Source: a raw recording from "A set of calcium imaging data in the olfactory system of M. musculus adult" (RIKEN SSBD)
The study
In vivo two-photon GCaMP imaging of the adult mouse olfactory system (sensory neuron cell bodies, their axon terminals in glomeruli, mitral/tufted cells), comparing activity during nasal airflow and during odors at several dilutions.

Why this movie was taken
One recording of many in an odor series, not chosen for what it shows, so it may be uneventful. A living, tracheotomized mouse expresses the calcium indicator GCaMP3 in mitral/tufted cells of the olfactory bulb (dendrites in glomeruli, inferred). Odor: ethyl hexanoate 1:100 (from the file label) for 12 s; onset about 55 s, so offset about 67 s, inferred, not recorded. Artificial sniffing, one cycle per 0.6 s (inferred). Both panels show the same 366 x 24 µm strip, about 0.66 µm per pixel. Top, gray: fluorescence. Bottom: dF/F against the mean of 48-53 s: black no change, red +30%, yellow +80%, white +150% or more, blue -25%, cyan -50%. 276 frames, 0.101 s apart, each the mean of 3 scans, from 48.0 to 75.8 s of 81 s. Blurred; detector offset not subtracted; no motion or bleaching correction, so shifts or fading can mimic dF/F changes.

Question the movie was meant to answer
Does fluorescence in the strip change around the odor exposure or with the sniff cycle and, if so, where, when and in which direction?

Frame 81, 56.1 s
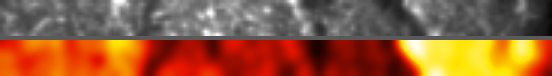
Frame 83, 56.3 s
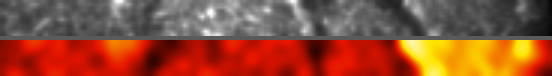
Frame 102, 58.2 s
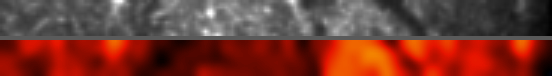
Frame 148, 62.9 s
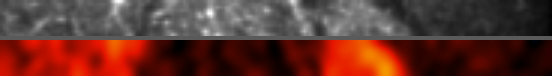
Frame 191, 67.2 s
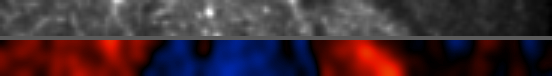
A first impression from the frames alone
Two persistent responders alternate within the sniff late in the odor. Seen: early frames show both high together (57.5, 59.1 s). Later the neighbour is high when the group across the gap is lower (60.6, 62.9 s) and reduced when that group peaks (61.4, 63.9 s). The notes place the sag about 0.1 s after each of those peaks. When the pulses stop, the neighbour brightens. Inference: an antiphase relation that develops over seconds could reflect build-up of lateral inhibition between glomeruli more than 100 µm apart, or a drift in the neighbour's own input phase. It would make output of the two glomeruli take turns inside each sniff.

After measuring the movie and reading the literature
One smell unit ripples opposite its neighbours
Late in a 12-second odor, one presumed glomerulus of the mouse smell centre stays bright but its small sniff-by-sniff ripple runs roughly opposite to its two nearest neighbours in four of four recordings of one field, and to the distant group first suspected of causing it in three of four; the cause is untested.

What could not be tested comes first. No axon recording, silencing or GABA block exists for this field, so lateral inhibition remains a guess; and the claim that the alternation develops over seconds is not significant in this movie (p 0.19).

In the olfactory bulb each glomerulus gathers the input of one receptor type, and its output usually pulses with each sniff. The strip shows four territories, presumably glomeruli. The left group (A) pulses steadily during odor, the central one (C) keeps its airflow rhythm, the right one (R) bursts and adapts. The fourth, N, rises slowly, stays up and outlasts the odor by about two seconds.

The first reader's frames are right. Between 6.6 and 11.7 s after onset N ripples opposite to its adjacent neighbours C and R (146-165 deg apart) in four of four movies. Against A it is 149-156 deg away in three of four and only 101 deg (CI 78-134) in the fourth. Before odor it ran near A and C; the turn of 104-179 deg is significant in each movie, while C's phase hardly moves. Further turning during the odor is significant in the three repeats. The turned patch fills N and stops at the dark gaps. Motion, averaging and detrending do not explain it. The ripple is only about 6% on a tonic 30-60%, and A never falls to baseline, so the two are opposed in phase, not alternately silent.

Does A cause it? A's pulses do not grow, and N's dip does not follow A's pulse size (r -0.03; weak, A varies little). Opposition is more consistent against C and R. With C and R removed, N still opposes A in two movies (-0.32, -0.37) but not in the others (-0.11, +0.23). N brightens when A stops in four of four, as release from inhibition would predict. After the odor, with A quiet, N's ripple is clear in two movies, absent in this one, pooled p 0.12. On balance I favour a change in N's own input (55%) over broad inhibition (30%) or inhibition from A (10%).

The nearest paper I opened, PMC8059884, shows adapting, facilitating and suppressive glomeruli over successive sniffs, mostly mirrored in their input. PMC12236928 shows early glomeruli suppressing later ones within a sniff. What remains new is a turn of phase at one glomerulus beside stable neighbours. The likely source paper concerns sniff phase but was unavailable, so it may already contain this. One field, one odor: a modest, repeatable new case of a known kind.

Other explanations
1. Build-up of lateral inhibition specifically from A: about 10%. For: N trough 0.03-0.12 s after the A peak; brightening when A stops, 4/4; in 2 of 4 movies N keeps a partial negative correlation with A after C and R are removed (-0.32, -0.37), which goes against my reading. Against: that partial is -0.11 in main and +0.23 in the fourth; A does not grow; cycle coupling to A amplitude r -0.03, p 0.83 (weak test, A varies little); N opposes C and R more consistently (4/4) than A (3/4).
2. Broad inhalation-locked inhibition from many glomeruli: about 30%. For: N opposes all neighbours; N's partial correlation with R is negative in 4/4 (-0.13 to -0.23). Against: C and R amplitudes fall or stay flat while N turns; no cycle coupling to C (r -0.17, p 0.33) or R (r 0.07, p 0.70).
3. Motion, bleed-through, display: under 5%.
4. Chance or processing: under 5%; four detrending methods agree within 10 deg.
5. Slow GCaMP3 filtering: delays all territories; would not turn N by over 100 deg while C stays (inference).

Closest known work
Nearest opened: PMC8059884 (passages): glutamate and calcium on mitral/tufted dendrites over repeated inhalations; adapting, facilitating and suppressive glomeruli, tonic components growing with concentration, suppression mostly mirrored in the input. Same: glomerulus-specific slow change over sniffs. Left as new: a turn of sniff phase to near opposition at one glomerulus while neighbours keep theirs; the passages I read treat amplitude.
PMC12236928 (passages): early glomeruli suppress output of later ones within a sniff for >180 ms; differs: optogenetic probing, not slow change of phase.
PMC7378796 (passages): sniff-locking and odor-evoked phase shift in putative mitral cells; single cells.
PMC4672005 (passages): mitral/tufted response profile changes with adaptation over sniffs; spikes.
PMC6597857 (passages): inhalation-linked suppression in mitral/tufted calcium, even to clean air; single-inhalation averages.
PMC3610170 (passages): sniff-coupled mitral/tufted calcium. PMC6367436 (abstract only): sparse lateral inhibition. Iwata 2017 not available: the decisive gap.

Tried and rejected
A-specific opposition (mixed, not consistent). Drift within main alone (p 0.19). Persistence after offset as a decisive test (inconclusive). Coupling of N dip to A, C or R amplitude (none). Motion: x drift 1-1.5 px, 0.03-0.10 px at sniff frequency after normalised registration; motion-only simulation <=0.0006 in N. No repeated frames; saturation 0.03%. Averaging 3 scans gives 6 samples per sniff: it trims amplitude by about 5% and cannot invert phase. Blur or scattered light from in-phase neighbours would hide, not create, opposition. The strip shows one 24 um slice of each territory, so the rest of N is unseen. The first reader's sparse stills alone could have suggested a false drift; all frames were used here.

